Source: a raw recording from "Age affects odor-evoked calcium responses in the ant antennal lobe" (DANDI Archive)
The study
The authors image calcium in the antennal lobe of living clonal raider ants (Ooceraea biroi), about two weeks or two months old (nurse-like or forager-like), during general odorants or alarm pheromones, to ask whether odour coding differs with age.

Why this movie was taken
It is one trial of that collection, not chosen for what it shows: a 20-day-old worker given 48% propionic acid, a general odorant, in paraffin oil. The same ant has at least one other propionic acid trial. GCaMP6s (brighter when calcium rises) is in Orco-positive olfactory sensory neurons, whose axons end in the glomeruli. Right antennal lobe; up is lateral, right anterior. Top row: mean of 4 planes 25-70 µm deep; bottom: mean of 4 planes 85-130 µm deep; glomeruli elsewhere are missed. Left: fluorescence, contrast set separately per row. Right: dF/F against the first 3 volumes (dark grey no change, brighter a rise, black a fall of 25% or more). 40 volumes, 1.21 s apart, 0-47.18 s; odour triggered 2.4-7.4 s. 0.385 µm per pixel. Planes are aligned in x and y only; depth motion (flicker, lobe-wide mottling) and bleaching (slow dimming) are uncorrected.

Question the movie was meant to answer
Does calcium in the sampled glomeruli change around the odour, and if so where, when and in which direction, as distinct from motion or bleaching?

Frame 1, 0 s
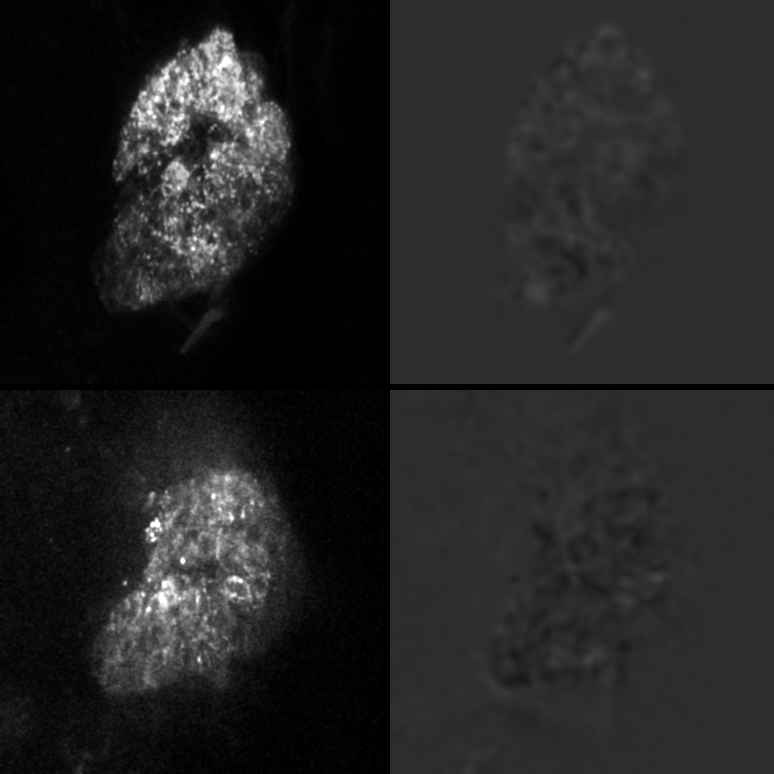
The axon terminals of Orco-positive olfactory sensory neurons fill this antennal lobe, and they are at rest, about 2.4 s before the odour is triggered. Their cell bodies sit in the antenna. In insects, neurons sharing an odorant receptor generally converge on the same glomerulus, where they synapse onto projection neurons and local interneurons. An odorant that opens receptor–Orco channels depolarises the neuron, spikes reach the terminal, and calcium enters through voltage-gated channels, which GCaMP6s reports as brightening. A response should therefore fill a glomerulus-sized patch. Propionic acid tests how many channels one general odorant recruits; in other insects acids are often sensed by ionotropic receptors that do not need Orco, so few or no responding glomeruli here would not mean the ant fails to smell it.

The terminals form a dense, granular neuropil, brightest laterally in the shallow planes, with a dark central gap that is probably core poor in sensory axons. Resting brightness mixes indicator level, axon density and depth with calcium, so it cannot rank activity. The dF/F is near zero, with only faint mottling, including a weak bright spot at the medial-posterior end. This volume belongs to its own baseline, so that mottling probably reflects slight tissue movement or noise.

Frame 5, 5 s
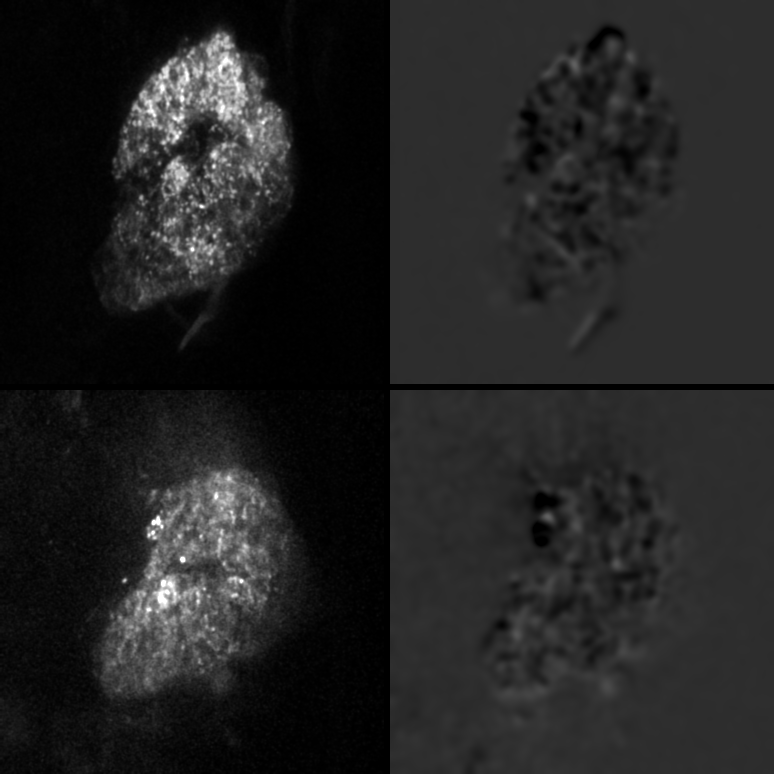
About 2.4 s after the trigger, the sensory terminals show no convincing calcium rise in any sampled glomerulus. Spiking across a glomerulus's convergent axons should brighten the whole patch, and GCaMP6s is fast enough to show it by now if odour reached the antenna promptly; the delivery lag is unknown.

Instead, from about 4 s and more strongly at 5 s, the neuropil breaks into fine dark and light mottling at both depths, mainly falls, darkest along the posterior and lateral margins of the shallow lobe. The lobe has probably shifted in depth: the ring-like glomerulus in the deep anterior neuropil has faded, the bright posterior cluster carries adjacent dark and light spots, and the thin process medial to the lobe has one bright and one dark edge, as it did before the odour. A handling or odour-evoked movement could cause this. Suppressed firing cannot be excluded, but these falls do not respect glomerular outlines.

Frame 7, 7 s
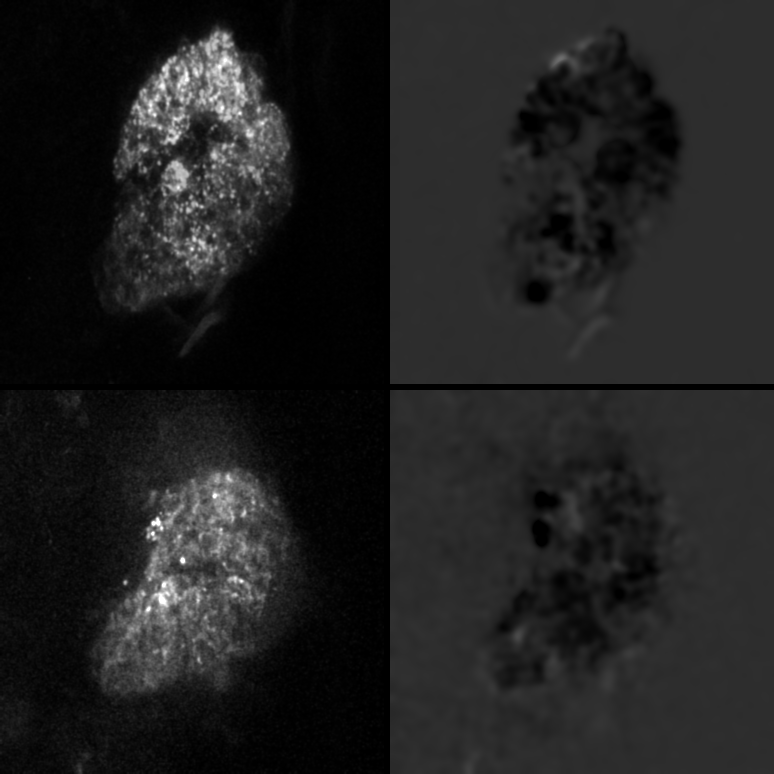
The sensory terminals still show no glomerulus-filling calcium rise late in the odour trigger. Instead they dim at both depths together, by 7 s averaging about 14% in the shallow planes and 11% in the deep ones, and the falls coalesce. Several shallow falls are now rounded and roughly glomerulus-sized, notably one anterior to the central gap and one at the medial-posterior end. Propionic acid could be lowering sensory firing: in Drosophila, some odorants reduce the constitutive activity of odorant receptors and so inhibit basal spiking (PMC5676773). GABAergic local interneurons could also inhibit the terminals, as through presynaptic GABA receptors in Drosophila (PMC4994068).

Movement competes, but explains the patch anterior to the gap less well: its fine axon grain is almost unchanged although it is about 20% dimmer, as expected if the same terminals dim in place. The bright glomerulus behind the gap stays near baseline while neighbours dim. Elsewhere the tissue does shift: the deep posterior cluster's paired dark spots vanish at 6 s and return at 7 s, and a thin bright rim appears along the lateral-posterior edge. The thin medial process has wavered from volume to volume since before the odour, so its changes do not mark a response. Rounded falls that persist with their grain intact would favour inhibition over a shift.

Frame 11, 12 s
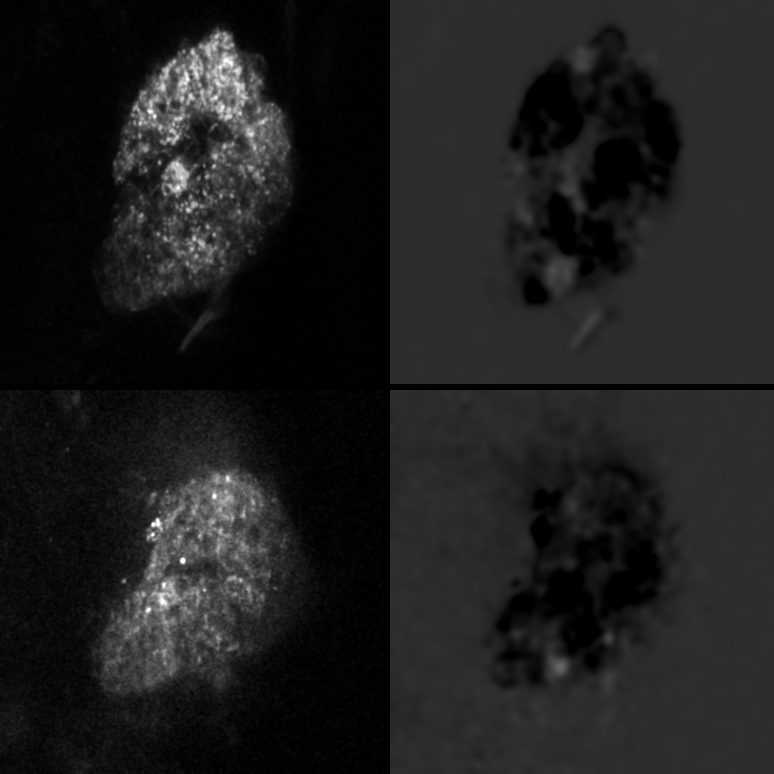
Many sensory terminals keep dimming after the odour trigger ends at 7.4 s, which now looks more like sustained suppression than a shift. The falls deepen without a pause to 12 s, when the shallow planes average about 23% below baseline and the deep ones about 20%. They stay at fixed sites: anterior to the central gap, along the anterior margin and in the posterior-lateral neuropil of the shallow lobe, and across its deeper middle. The fine axon grain inside the fallen patches is about as well preserved as elsewhere, so most of the same terminals are still in the planes, only dimmer. Bleaching alone should not be so patchy, since the bright glomerulus behind the gap stays at baseline. Loss of tonic firing or GABAergic inhibition, with slow calcium clearance and GCaMP6s decay, could produce this lag. A related GCaMP is pH-sensitive in the biological range (PMC8660884), so acid reaching the tissue is another, untested possibility.

A compact rise also emerges medially from about 10 s in the deep planes and reaches roughly 22-26% at both depths by 12 s. It is probably one glomerulus, or neighbours, being excited late, but it lies beside a shallow fall, so displacement remains possible.

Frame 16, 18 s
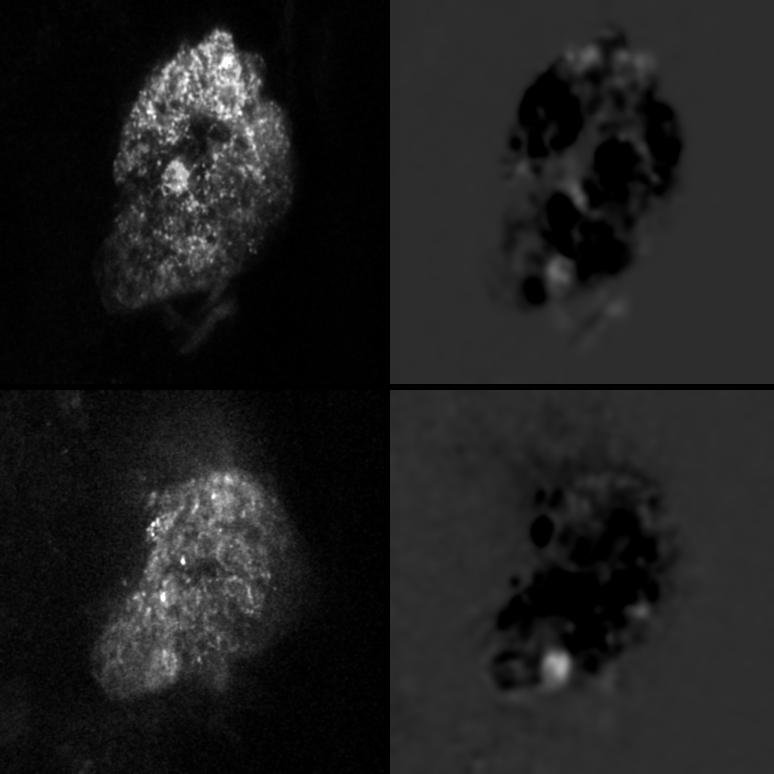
Most sampled sensory terminals have not regained baseline fluorescence about 11 s after the odour trigger ended. The shallow falls hold their sites from 12 to 18 s, while those across the middle of the deep lobe broaden and largely merge, reaching about a third below baseline. Lasting inhibition or reduced firing would do this. Some drift in depth has joined in, because the fine axon grain matches the start less well than at 12 s, but it is still largely preserved inside the falls, so drift is unlikely to be their main cause.

The medial-posterior rise is the clearest candidate for excitation. It is compact, roughly glomerulus-sized, and by 18 s visible in the deep fluorescence too. In the deep planes it fluctuates, stronger at 15 s, weaker at 16–17 s, strongest at 18 s, when brightening along the shallow lateral margin suggests that movement exaggerates it. Its shallow counterpart climbs more smoothly, from about 22% at 12 s to about 45% by 17-18 s, which fits a slow calcium rise better than jitter. Such slowness is not unusual in these recordings: in another ant given an alarm pheromone, a deep glomerulus was still brightening at 18 s. Lingering odour or slow modulation of the terminals could explain it.

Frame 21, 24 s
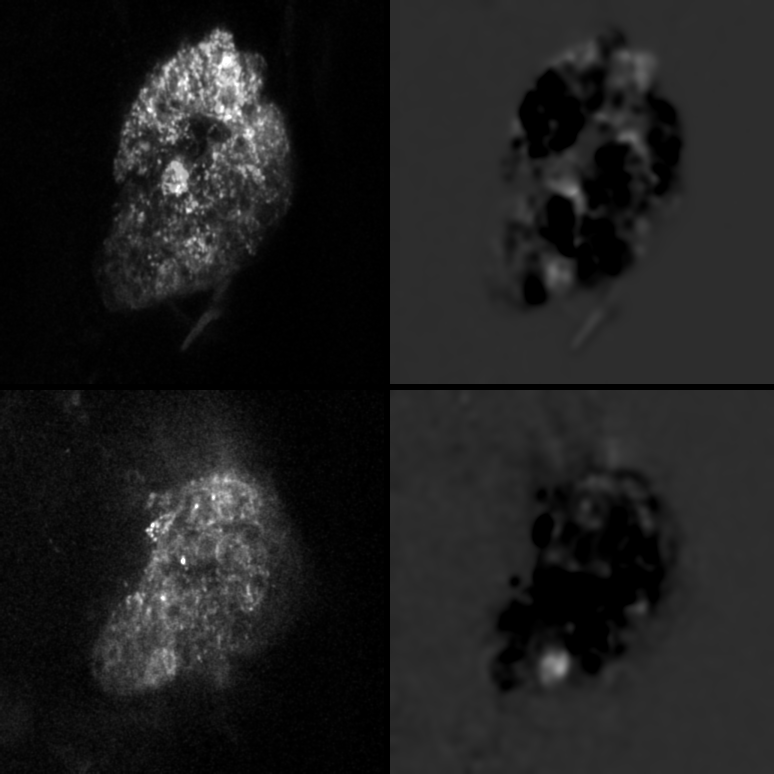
The sensory terminals begin to diverge by depth at 24 s, about 17 s after the trigger ended. The shallow falls keep their sites but ease slightly, from about 23% below baseline on average at 12 s to about 18%, partly by filling in anterior to the gap; the deep falls spread a little further. Partial recovery argues against bleaching as the main cause of the shallow falls. A patch near the shallow anterior-lateral margin has also risen, to about 20% above baseline, with its axon grain intact. A slow calcium rise or slow drift could cause this.

Drift in depth now adds more to the picture. Grain inside the shallow falls has changed further since 18 s, and by 24 s several ring-like glomerular outlines have emerged in the deep lateral neuropil, with thin paired bright and dark arcs along its margin. In honeybees sensory axons end mostly in the glomerular rind, so rings would appear where a plane cuts through a glomerulus's middle. Calcium changes alone would hardly redraw this anatomy.

The medial-posterior glomerulus remains the best candidate for excitation. In the deep planes its rise weakens at 19 s, is strong at 21 s, nearly fades by 23 s and rebounds at 24 s. The shallow counterpart dips for one volume at 22 s but otherwise stays about 40-50% up, including at 23 s. Movement therefore probably sets the fast fluctuations, over a more sustained rise.

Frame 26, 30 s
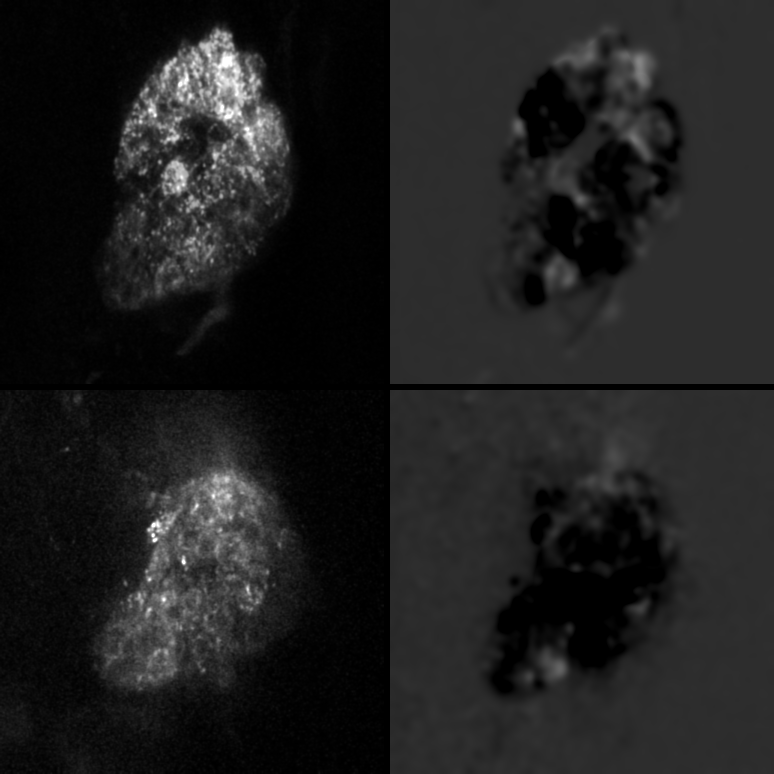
The shallow sensory terminals continue to recover slightly through 30 s, nearly 23 s after the trigger ended, averaging about 14% below baseline, while the deep terminals stay about a quarter below. Most falls keep their sites. At the shallow anterior margin, the solid fall of 24 s starts to hollow and by 30 s its centre is near baseline inside a dark rim. Terminals there could be recovering from inhibition, but a plane sliding from a glomerulus's middle toward its axon-rich cap would also fill the centre first. The anterior-lateral patch goes on rising, to about 35% above baseline, too slowly and too late for a simple response to the odour pulse.

Movement is still at work. The ring-like outlines in the deep lateral neuropil blur back into granular texture.

The medial-posterior glomerulus weakens in the deep planes by 25 s, is faint at 27 s, partly returns at 28 s and is modest at 30 s, so its 24 s rebound was probably partly displacement. Its shallow counterpart stays about 30-40% above baseline throughout, so a sustained calcium rise remains plausible.

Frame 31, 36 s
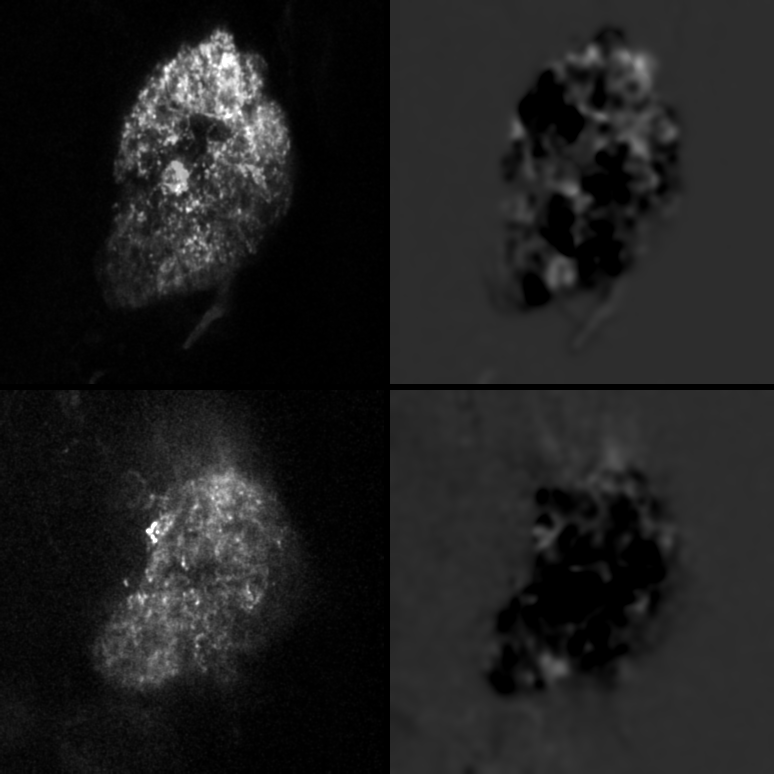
The medial-posterior sensory terminals brighten again almost 29 s after the odour trigger ended. The deep rise strengthens at 31 s, peaks around 34-35 s at up to about 80%, then fades sharply to under 30% by 36 s. GCaMP6s decays slowly, so losing most of the signal in one volume fits best with the glomerulus sliding out of the sampled deep planes. The shallow counterpart, partly hollow at 36 s, barely follows: it stays about 35-45% above baseline throughout, as expected if a sustained rise underlies the jumps.

Other structures switch too. The dark rim at the shallow anterior margin comes and goes, while the centre ends about 15% above baseline. A true recovery from inhibition should stop near baseline, so slow drift probably contributes there. The bright deep posterior cluster also becomes more compact and returns to about its starting brightness. The larger falls persist anterior to the gap, posterior-laterally and across the deep middle, though by now the axon grain within them matches the start less well, so suppression and lasting drift are both likely to contribute.

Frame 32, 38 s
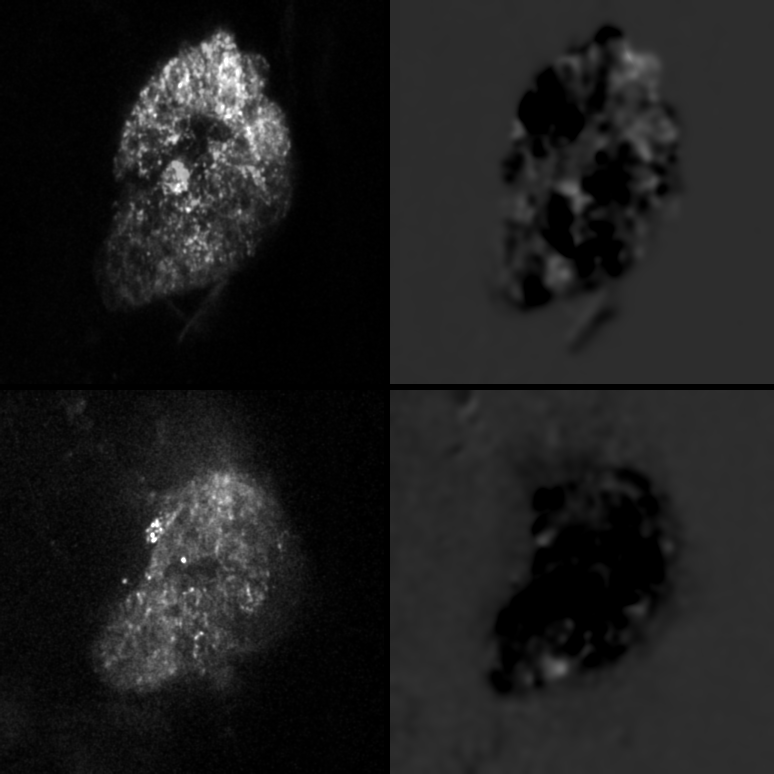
The sensory terminals in the deep planes lose more fluorescence within a single volume, about 30 s after the odour trigger ended, and their separate falls merge into an almost continuous block. Such a step could reflect widespread inhibition, but displacement is more likely. The diffuse glow just lateral to the deep lobe, where no glomeruli are resolved, flips from above baseline to slightly below. The compact posterior cluster separates into several spots and a dark gap becomes clearer in the middle of the deep neuropil.

The shallow terminals barely join in: their main falls and the anterior-lateral brightening keep their places. The medial-posterior glomerulus stays about 30% above baseline at both depths, its deep part slightly more compact than at 36 s. Its persistence through a step that dims most of the deep lobe fits a sustained rise, though its late, gradual onset leaves a link to propionic acid uncertain.

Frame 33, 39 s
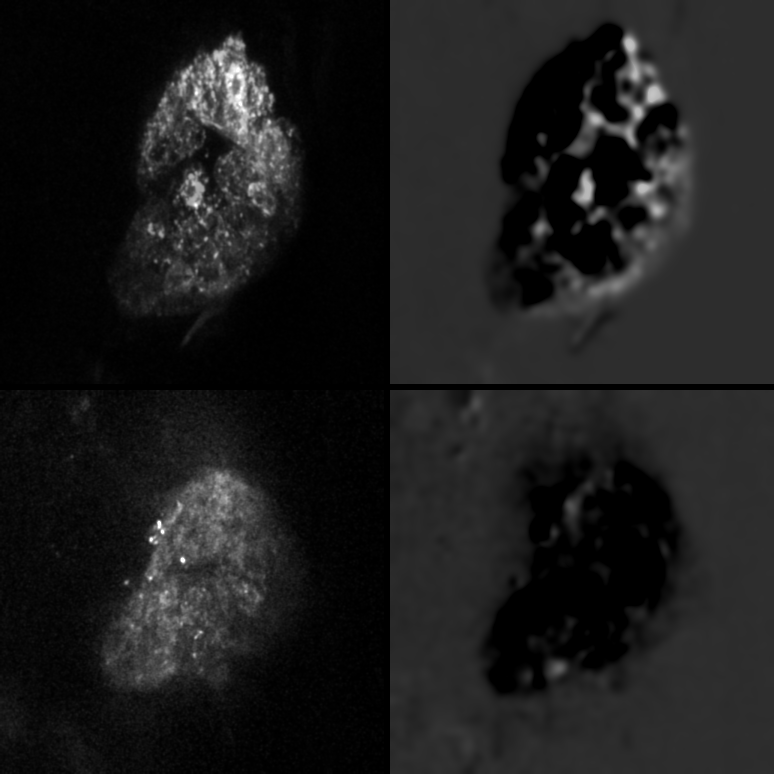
The shallow lobe has probably jerked within one volume, so its sudden dF/F changes say little about calcium in the sensory terminals. Its neuropil lies about 6 µm further anterior and medial than at 38 s, with falls along the posterior-lateral edge it vacated and rises along the anterior and medial edges it now occupies. Firing or inhibition would not move the lobe's outline.

The planes have also cut new anatomy, as almost none of the earlier axon grain matches in place. The bright glomerulus behind the central gap changes from solid to hollow, its rise only reflecting its new position, and a second ring-like glomerulus resolves anterior to the gap, whose borders sharpen. This fits sections through glomerular middles, between axon-rich rinds. A muscle contraction or struggle by the ant is a plausible cause, but neither is visible.

The deep lobe shows no sideways offset after alignment, but it dims further and loses much of its grain, so it has probably moved in depth. The medial-posterior glomerulus keeps a smaller deep rise, while its shallow counterpart is lost from the site it occupied. In a volume this displaced, that loss says nothing for or against excitation.

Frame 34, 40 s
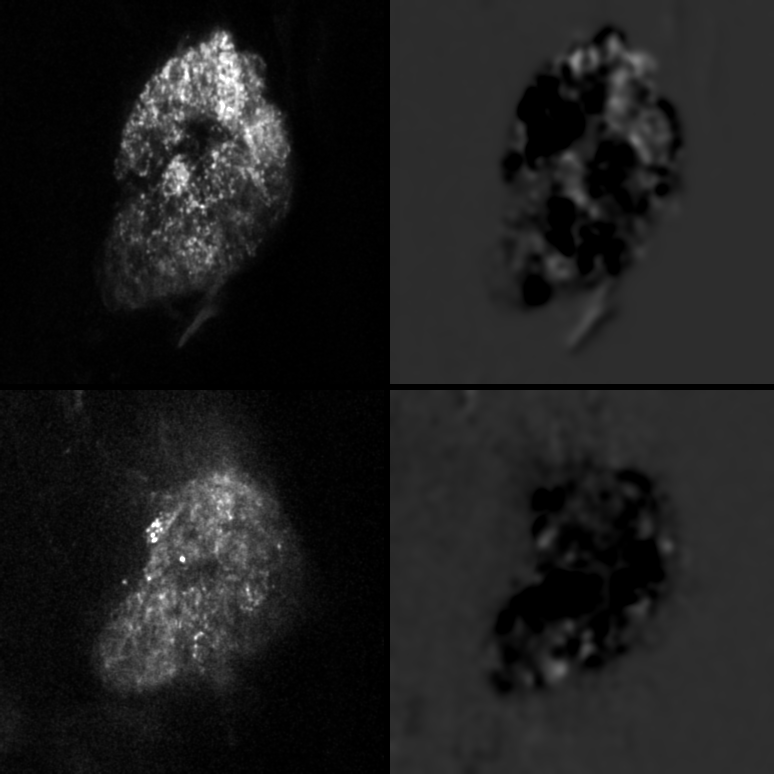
The shallow lobe has sprung back to within a fraction of a micrometre in one volume, which supports a brief jerk at 39 s rather than a calcium event in the sensory terminals. The strong rises along its anterior and medial edges vanish. The bright glomerulus behind the central gap is solid again and the ring anterior to the gap is lost, as expected if the planes have left the glomerular middles.

Rounded shallow falls reappear at their earlier sites: posterior-laterally, anterior to the gap and at the medial-posterior end. Anterior to the gap the starting axon grain returns too, yet those terminals are still more than a quarter dimmer, which favours suppression, or another true dimming, over a lasting depth offset at that site. Posterior-laterally the grain returns less well, so an offset may still contribute. The deep block seen at 38 s breaks up, with lateral and medial patches back near baseline while the middle stays low, so its merging was probably mostly displacement.

The medial-posterior glomerulus keeps a modest deep rise of about 28% and regains a weaker shallow one of about 13%, so it too outlasts the jerk.

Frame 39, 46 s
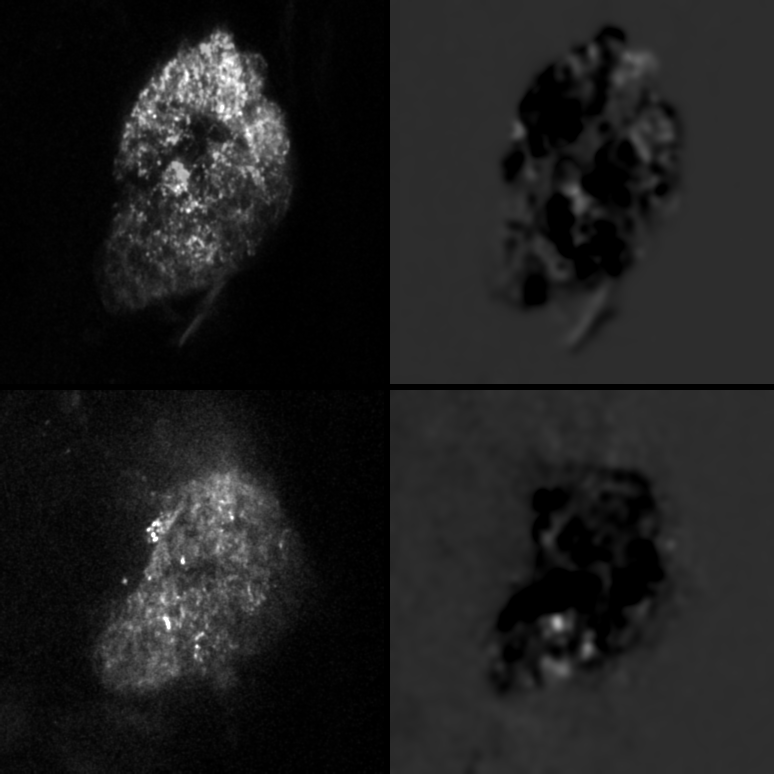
The sensory terminals show no new glomerulus-filling rise almost 39 s after the trigger ended; the new bright signals come from compact structures. In the deep medial neuropil a short, intensely bright rod appears between 42 and 44 s, just lateral to the medial-posterior glomerulus, and persists to 46 s. A string of puncta slightly anterior to it has brightened since about 40 s. A firing glomerulus should brighten across its whole patch of convergent axons, so these are probably bright fibres or autofluorescent inclusions carried into the planes by movement, though a local calcium event in a single axon cannot be excluded. No such rod appears in this ant's other propionic acid trial.

Movement again accompanies it: the bright shallow glomerulus behind the gap becomes more hollow at 44 s and solid by 45 s, a milder echo of the 39 s jerk. The medial-posterior glomerulus almost loses its deep rise at 42-44 s and regains about 26% by 46 s, while its shallow counterpart is now close to baseline. The sustained rise there has therefore largely faded, or the glomerulus has left the shallow planes. The main falls keep their sites, so suppression with some depth offset remains the likely reading.

